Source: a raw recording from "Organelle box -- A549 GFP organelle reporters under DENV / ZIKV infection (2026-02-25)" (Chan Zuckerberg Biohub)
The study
Live A549 human lung adenocarcinoma cells, each well carrying one GFP-tagged organelle marker, were imaged in 3D every 6 h on a spinning-disk confocal in two uninfected wells, one Dengue-virus well and one Zika-virus well per marker. The collection pairs organelle reporters with label-free phase across infection conditions.

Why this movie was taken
It is one of 9 fields from the Zika well (D1) for EDC4, a marker for P-bodies; it was not chosen for what it shows and may be uneventful. Left panel: GFP-EDC4, the archive's maximum projection, which may not span the cells' whole depth, shown with gamma 0.7 and fixed contrast; the brightest parts can saturate. Right panel: label-free phase of the same field, one plane, reconstructed from brightfield. No channel reports which cells are infected. Scale 0.352 µm per pixel. Only 4 frames, at 0, 6, 12 and 18 h after the first; filming began a few hours after virus was added, dose not given. Cells can move, divide or detach unseen between frames. No correction for bleaching, drift or focus.

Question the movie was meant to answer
Do the distribution and brightness of GFP-EDC4, and the shape and number of the cells, change over 18 h in a Zika-exposed well, and if so, how does this compare with uninfected and Dengue wells?

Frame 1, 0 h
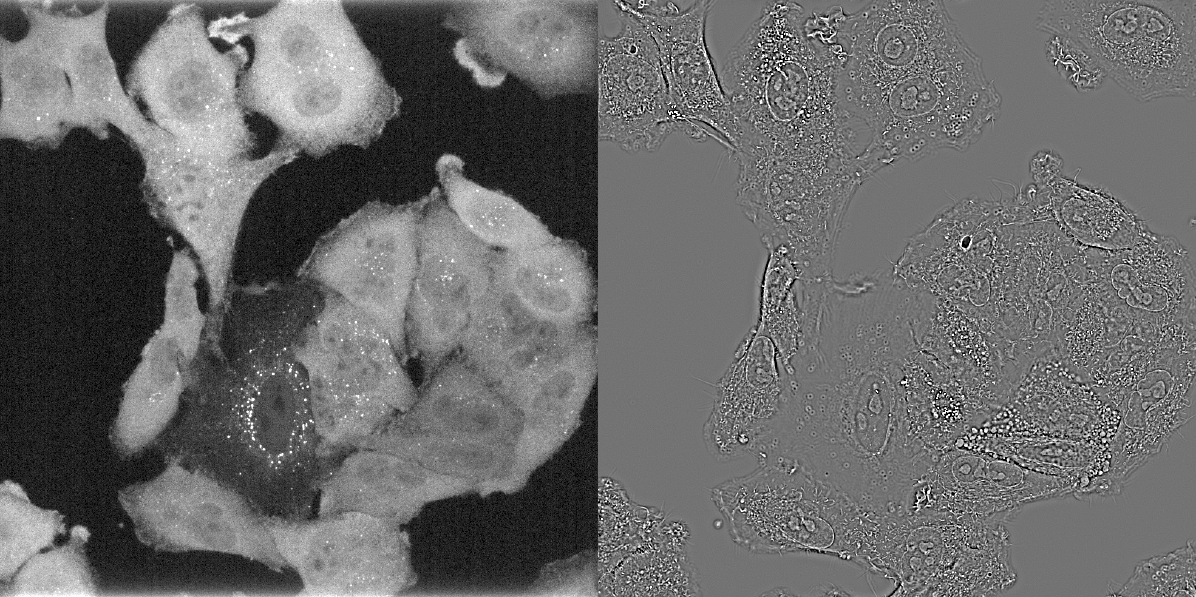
A549 cells, an epithelial line from lung adenocarcinoma, turn over mRNA partly through decapping. EDC4 is the scaffold that brings the decapping enzyme DCP2 together with its activator DCP1, and XRN1 then degrades the uncapped RNA. EDC4 exchanges between a dispersed pool and P-bodies, condensates of these proteins and repressed mRNAs. Zika virus, a positive-strand RNA virus, replicates on remodelled ER. Related flaviviruses have been reported to shrink P-bodies in HeLa cells and, with Dengue in A549 itself, to draw XRN1 to replication sites [PMC5309953]; flavivirus RNA also stalls XRN1 [PMC3939463]. The test here is whether P-bodies dwindle, grow or redistribute, and whether cells survive.

At this first time point the cells are mostly well spread and joined in islands, with intact nuclei and nucleoli in phase and no widespread rounding. Most hold GFP-EDC4 largely dispersed through the cytoplasm, fainter over nuclei, with a few to some dozens of small puncta, probably P-bodies. One broad, flat cell differs sharply: its dispersed signal is only about a third of its neighbours', yet more than fifty bright puncta ring its nucleus. It may partition more EDC4 into condensates, express less reporter, or simply be thinner, which lowers the projected haze; with so little haze, autofluorescent lysosomal granules are also possible. Two adjoining cells in the large island are bordered by refractile droplets, possibly lipid. Neither feature identifies infection: droplet-rich cells occur in an uninfected well too, so this is probably ordinary cell-to-cell variation.

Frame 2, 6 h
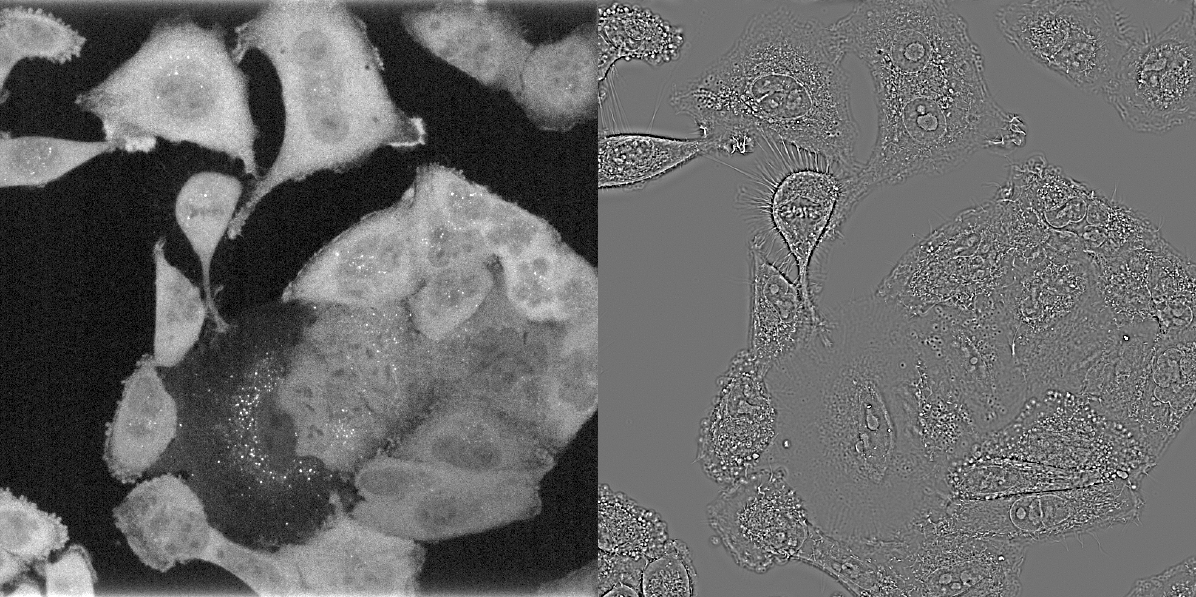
The culture is still cycling: the cell that bridged the upper group and the large island, or one that took its place, has entered mitosis. It has rounded into a pear shape, trailing retraction fibres and one long attached process, and a bar across its middle excludes GFP-EDC4 and matches aligned chromosomes in phase, so it is probably in metaphase. The spread cell held a few dozen small puncta; this one shows two clear ones and some faint specks. In human U2OS cells P-bodies disassemble around mitotic entry [PMC3534667], which would release EDC4 into the cytoplasm. The change is only suggestive here, because the cell's footprint has shrunk to roughly a third and its thicker haze could hide small P-bodies. It needs no viral explanation.

The weakly labelled flat cell keeps many bright puncta, now scattered more to one side of its nucleus than in a ring. The upper cells have pulled apart, the two droplet-bordered cells persist, and no widespread cell death or general loss of puncta is evident.

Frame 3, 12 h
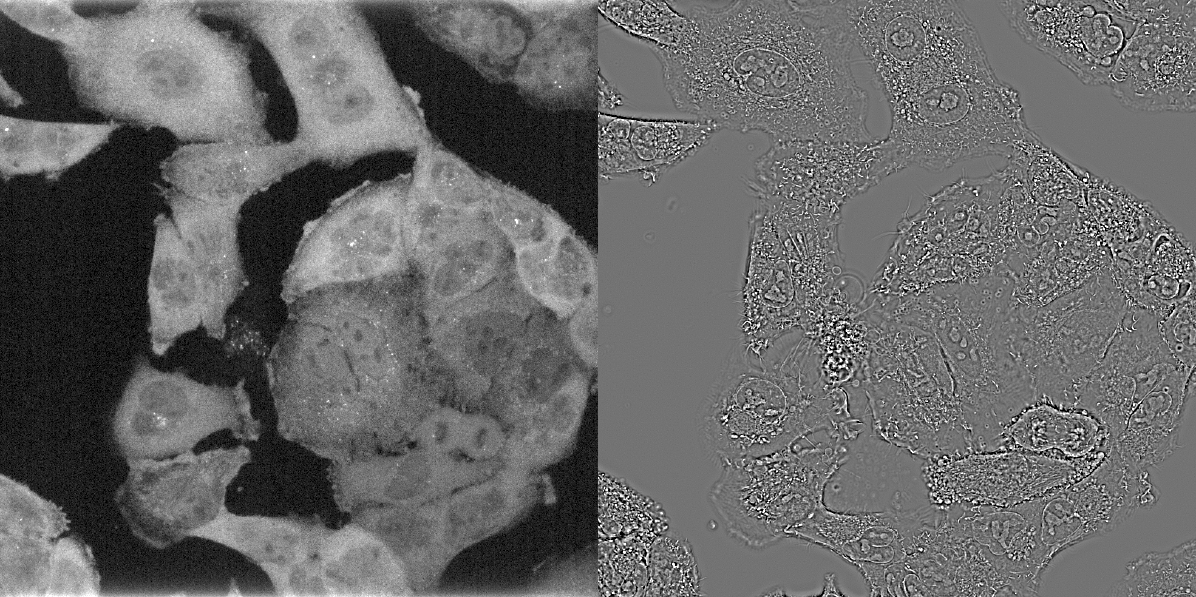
Division and death now run side by side. One of the droplet-bordered cells in the large island is in late anaphase or telophase: it is oval and slightly pinched, and two bars that exclude GFP-EDC4 match separated chromosome sets about 14 µm apart in phase. It shows almost no puncta, as expected if P-bodies disperse in mitosis, and its droplets evidently do not prevent division. The earlier mitotic cell appears to have finished; two spread cells occupy its place, probably its daughters, each with a few puncta again.

The weakly labelled flat cell has lost its hold on the substrate and probably died. About half its territory is bare, and a shrunken, granular, refractile body with a bleb-like ring sits near its former upper edge, still holding a cluster of puncta in almost no haze. Zika can kill infected cells, although RIG-I signalling protected A549 cells in a low-dose study [PMC7349056]; crowding, senescence or ordinary death could also explain one loss.

Large compartments that exclude GFP-EDC4 have appeared beside the nuclei of a few cells, clearest in an upper-right cell and at the large island's outer edge. They are probably membrane-bounded vacuoles. The moderately labelled cell beside the gap shows fewer bright puncta than at 6 h as it spreads, while its upper neighbour keeps a cluster, so punctum changes remain cell-specific.

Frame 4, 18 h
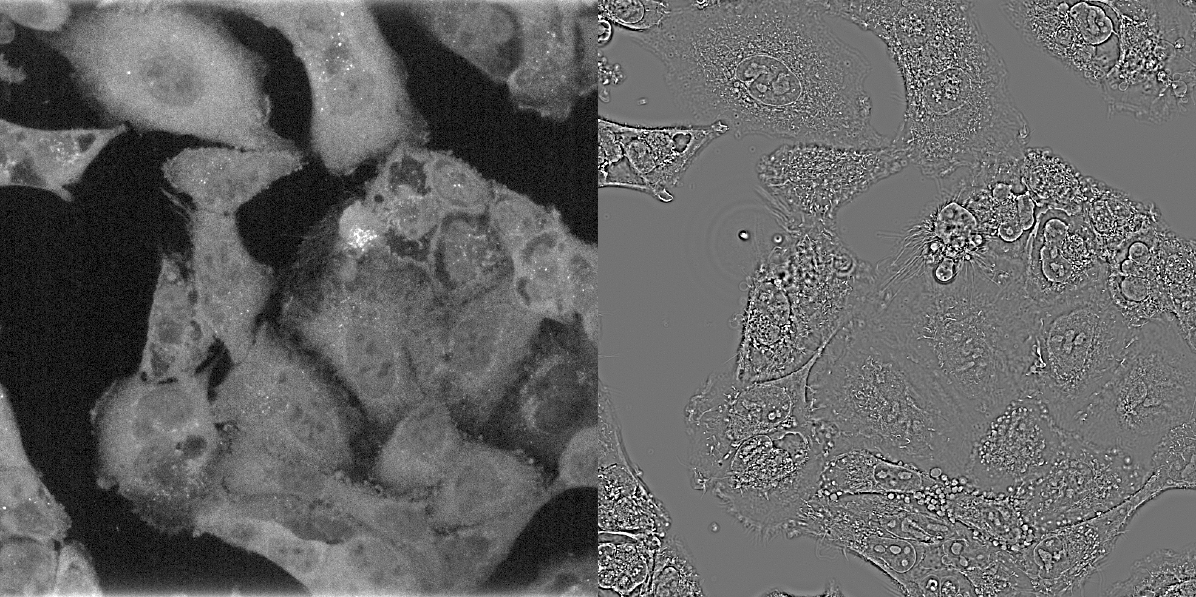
Several cells are now swelling with vacuoles, and a second cell is collapsing. Along the large island's upper edge, cells carry wide, smooth compartments that exclude GFP-EDC4 and are therefore probably membrane-bounded lumens. They lie against the nuclei, some of which look indented or lobed with nucleoli still visible. Cells at the left edge and lower left have similar holes, and the upper-right cell's vacuole persists. Zika is known to cause such vacuolation, with dilated ER, in other human cells [PMC6971992, PMC7508361]. One field from each uninfected well shows no such compartments at this time, a second field of the Zika well shows several, and one of two Dengue fields has one clear example. Infection is thus a plausible cause, but no marker shows which cells are infected.

The upper neighbour that kept a bright cluster has apparently shrunk into a blebbing body, leaving a fan of retraction fibres. Its puncta are packed and much brighter; P-bodies may be growing or merely crowding as the cell contracts, and autofluorescent granules remain possible.

The anaphase cell is gone and at least three droplet-bordered cells occupy that region, so its division was probably completed. Flat cells have spread across nearly all the gap left by the first death, still with small puncta, so P-bodies are not generally lost.

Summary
EDC4 scaffolds the mRNA-decapping machinery and exchanges between a dispersed cytoplasmic pool and P-bodies. At 0 h most A549 cells were well spread, with abundant dispersed GFP-EDC4 and variable numbers of small puncta; one flat cell combined weak dispersed signal with many bright perinuclear puncta. By 6 h a cell bridging two groups was in mitosis, probably metaphase, with few clear puncta. P-body disassembly or a thicker, rounded cell could explain that. By 12 h two spread cells, probably its daughters, carried a few puncta, and a droplet-bordered cell was in late anaphase or telophase, almost without puncta. The flat, punctate cell had apparently died, leaving a granular remnant, and a few cells held vacuole-like compartments. By 18 h more cells contained them; they excluded EDC4 and pressed against indented or lobed nuclei. Another cell was collapsing around tightly packed bright puncta. Neighbours had meanwhile spread over nearly all of the earlier gap. The culture thus combined division and gap closure with growing, uneven damage.

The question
Partly answered. GFP-EDC4 distribution changed in individual cells. Bright puncta became sparser by 12 h, partly because the flat cell was lost, but puncta persisted to 18 h. Bright puncta also became sparser in an uninfected field and in both Dengue fields, while another Zika field stayed about level, so no Zika-specific P-body change is supported. Dispersed signal fell by about a quarter over 18 h, against 15–20% in two uninfected fields, 16–30% in two Dengue fields and 18% in the second Zika field; bleaching, focus and cell spreading prevent reading this as less EDC4. Cell shape separates the wells better: vacuole-like swelling appeared at 12 h and widened by 18 h in both Zika fields, was not seen in the two uninfected fields, and was clear in one cell of one Dengue field. Two divisions and two apparent losses, with cells crossing the field edges, give no reliable trend in number here, whereas the two uninfected fields kept filling in. One well and few fields, without an infection marker, make Zika a plausible but unproven cause.

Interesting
1. Vacuole-like compartments spread among cells between 12 and 18 h, several indenting nuclei. They may be dilated ER, as reported for Zika elsewhere [PMC6971992, PMC7508361], or swollen endolysosomes. I am confident that they exclude EDC4 and recur in a second field of this well, but not of their origin. Image ER and endolysosomal markers, stain viral antigen, and score all matched fields.

2. The two collapsing cells ended with clustered bright puncta, but differed beforehand: one had weak dispersed signal and many puncta from 0 h, the other stronger haze and a small cluster. Condensation before death is possible; crowding or autofluorescent granules are equally plausible. Test DCP1A or DDX6 co-staining, untagged cells, and imaging every few minutes with a death dye.

3. The moderately labelled cell beside the flat cell contained narrow, elongated EDC4-poor slits at 6 and 12 h, the longest matching a sharp ridge beside a nucleus in phase. They could be membrane folds, a boundary between overlapping cells, bundled actin or packed organelles; the slits are clear, their identity is not. Test with actin, membrane and mitochondrial dyes in 3D.

